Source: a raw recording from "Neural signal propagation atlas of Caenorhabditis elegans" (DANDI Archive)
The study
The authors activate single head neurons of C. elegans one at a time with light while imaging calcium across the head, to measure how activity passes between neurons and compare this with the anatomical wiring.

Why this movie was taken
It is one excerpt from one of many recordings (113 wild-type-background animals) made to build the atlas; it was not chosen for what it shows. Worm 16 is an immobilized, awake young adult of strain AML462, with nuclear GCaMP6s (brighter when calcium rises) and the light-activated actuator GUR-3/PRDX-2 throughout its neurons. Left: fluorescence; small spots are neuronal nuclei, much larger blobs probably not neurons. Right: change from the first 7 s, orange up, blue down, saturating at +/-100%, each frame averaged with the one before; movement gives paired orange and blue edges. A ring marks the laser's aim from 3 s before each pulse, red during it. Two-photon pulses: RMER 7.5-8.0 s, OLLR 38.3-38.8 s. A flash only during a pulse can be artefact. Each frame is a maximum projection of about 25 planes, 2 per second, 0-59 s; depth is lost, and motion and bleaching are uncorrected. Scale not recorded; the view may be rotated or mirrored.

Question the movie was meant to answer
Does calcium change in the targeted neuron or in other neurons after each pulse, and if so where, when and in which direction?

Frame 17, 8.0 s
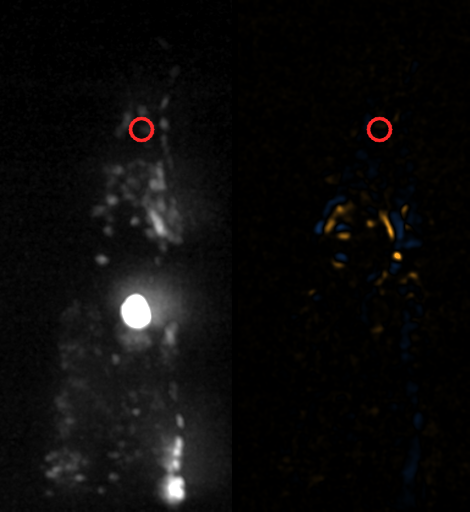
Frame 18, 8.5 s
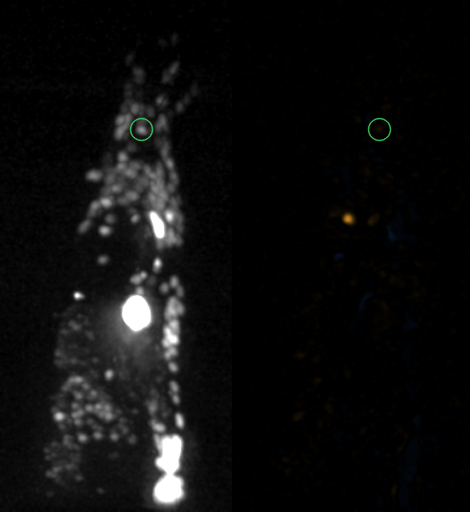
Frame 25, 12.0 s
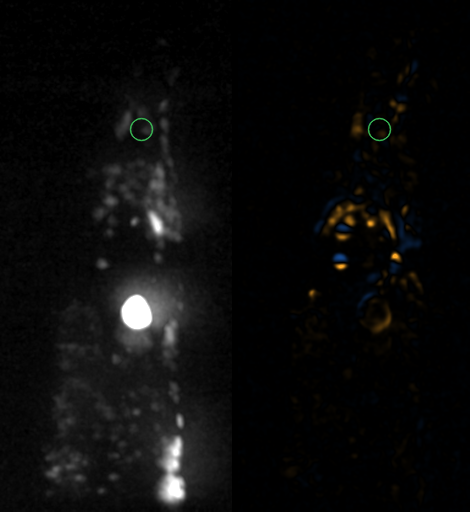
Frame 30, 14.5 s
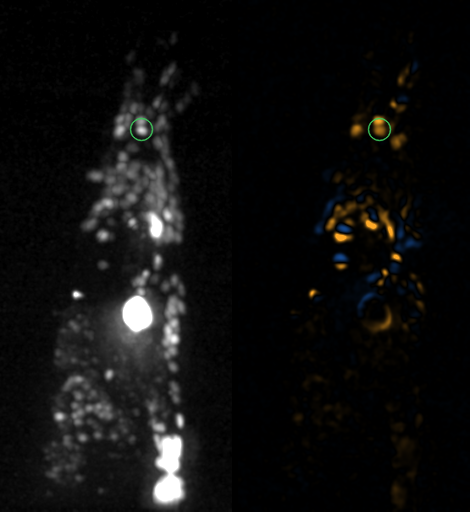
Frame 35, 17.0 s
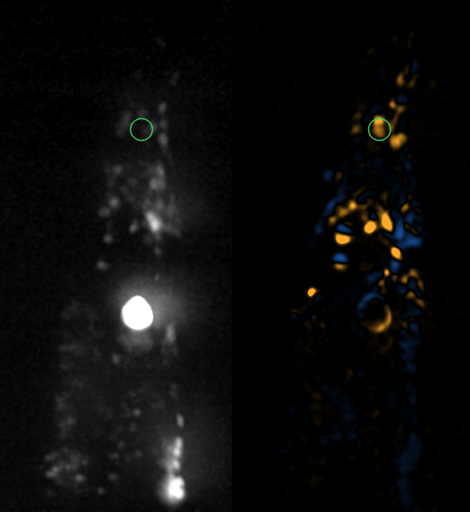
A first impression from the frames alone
A nearly silent neuron switches on within half a second of RMER's pulse, about four seconds before RMER itself visibly rises. Frames: the nucleus is dark before the pulse and is the strongest compact gain at 8.5 s, when the tissue has returned to its starting position. It has no matching loss and fades over about seven seconds. Established: nuclear GCaMP lags calcium, so the underlying activity probably began during or just before the pulse. Inference: RMER could act on it before its own nuclear signal shows, or it could be an off-target or light-sensitive cell. It could also report the tissue twitch that began by 7.0 s, before the laser, as a proprioceptive or pharyngeal neuron would. A smaller rise recorded in the notes near 25-30 s shows it can also be active without a pulse.

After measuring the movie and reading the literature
One quiet neuron fires beside a twitch and pulse
In one immobilized worm, one nearly dark nerve cell switched on once, within about a second of a laser pulse aimed at a different neuron, but the tissue had twitched just before that pulse, and four later twitches and one later pulse gave no comparable flash, so the cause is unknown.

Which cell this is, and whether it follows RMER pulses in general, could not be tested: there is no colour identity, one RMER pulse and no sham. What can be said is narrow. One nucleus at the edge of the dark gap behind the nerve ring, in one worm, is nearly invisible for seven seconds and then switches on once. Even frames go from 7.9 (SD 0.7) to 34 counts at 8.5 s; odd frames leave baseline at 8.0 s and peak at 10 s. Decay takes about 5.8 s. Of 424 peaks followed through the clip, it is the only one to at least double in a single step and stay up.

It is probably not made by projection or movement: 14 of 15 registered patches are back at zero shift at 8.5 s, and the rise appears in both sweep types. Stray laser light is confined to frame 16. RMER's own signal rises about four seconds later, though sampled only once a second. The observation stands.

The cause does not follow. One neighbour had moved about 4 pixels in the sweep before any stray laser light, while another had not yet moved in that sweep. So a twitch began just before the pulse, and a lasting tissue displacement followed from about 9 s. This makes a shared motor event the least poorly supported reading. But of five large gap excursions only the first was followed by a flash, so the nucleus is not a general movement sensor. I also tested whether it rides with the pharynx: its shift lies between gap and ganglion nuclei, so pharyngeal identity remains a guess.

A laser effect outside RMER is nearly as likely: the jump falls in the first post-pulse sweeps and every neuron carries the actuator. The OLLR pulse, aimed about 22 pixels away, gave nothing. A weaker rise near 22-30 s without a pulse shows the cell can be active spontaneously, and a 59-s excerpt hides how often. Signalling from RMER would have to precede RMER's visible rise by seconds.

None of five other movies showed a matching off-target onset, but none stimulates RMER.

The nearest paper opened, PMC8331187, shows the pharyngeal neuron M1 brightening to light and driving pharyngeal muscle; it applies only if this cell is pharyngeal. The source paper notes pumping, tissue deformation and trial variability, and captions M1-evoked contraction; its averaged map may include RMER pairs, not checked. What remains new is a single unidentified event. Naming the cell and aligning it to every RMER pulse and twitch in the full recording would settle it.

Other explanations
1. Laser-evoked other than through RMER: a neurite of N in the focus, scattered light, or light sensitivity (about 27%). For: first post-pulse sweep; only one such jump by any of 424 peaks in the whole clip, and it falls there; pan-neuronal actuator; pharyngeal I2, I4, MI and M1 carry native gur-3 (PMC8331187). Against: N is about 97 display px from the ring; the OLLR pulse, about 22 px from the RMER aim, gave nothing; the paper reports spatially confined stimulation.
2. Spontaneous activity, coincident with pulse and twitch (about 20%). For: a weaker rise near 22-30 s with no pulse; n = 1. Against: tight timing.
3. RMER signals to N (about 13%). For: order after the pulse. Against: RMER's own rise is 3.5-4.5 s later; preceding twitch; no RME-to-pharynx report in one brief search.
4. Artefact of plane sampling, movement or laser (about 5%). Against: both sweep types, registered neighbours, persistence over 5 s after stray light ended.

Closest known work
- PMC8331187 (Sando 2021; passages opened), nearest: pharyngeal M1's soma brightens acutely to light in immobilized worms and M1 drives pharyngeal muscle. Same only if N is pharyngeal, which is unproved: acute activation together with tissue contraction. Differs: named cell, 20 animals, wide-field light. Left as new: one unnamed nucleus, one event, beside an RMER pulse.
- PMC10632145 (source; passages opened): M1 stimulation moves neighbouring neurons. Differs: RMER was the target and movement came first.
- PMC11228852 (TWISP; passages opened): same actuator; no such event in the passages returned.
- PMC9521893 (not opened; abstract): I2 senses hydrogen peroxide and light.
- PMC4791602 (not opened): nervous control of pumping.
- PMC4408612: tried, not in the open collection.

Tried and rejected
- Artefact of preparation: maximum projection could hide N under or reveal it from another plane, and the excerpt hides how often N fires in the rest of the recording. Projection is unlikely to make this rise (both sweep types, registered neighbours); excerpting could make the coincidence look special. The right panel's two-frame averaging was avoided by measuring the left panel, which clips at 176 counts; N never reached that.
- Pharyngeal co-movement: tested in a check, inconclusive; withdrawn as evidence.
- Twitch-driven flash: 1 of 5 large excursions; counts against a general rule.
- Whole-frame motion score: missed the 7.0 s twitch, so cannot show absence in other movies.
- Detector: two hits at 5.0 s were the drawn ring; hits at 14.0 s in odd frames fall in tissue that was moving and were not followed up. It did find rises at or near the target in the ASER and RMDDR movies.
- Tracking: neighbour A's odd-frame track jumped at frame 21; the box maximum for N in a check included A and was not used.

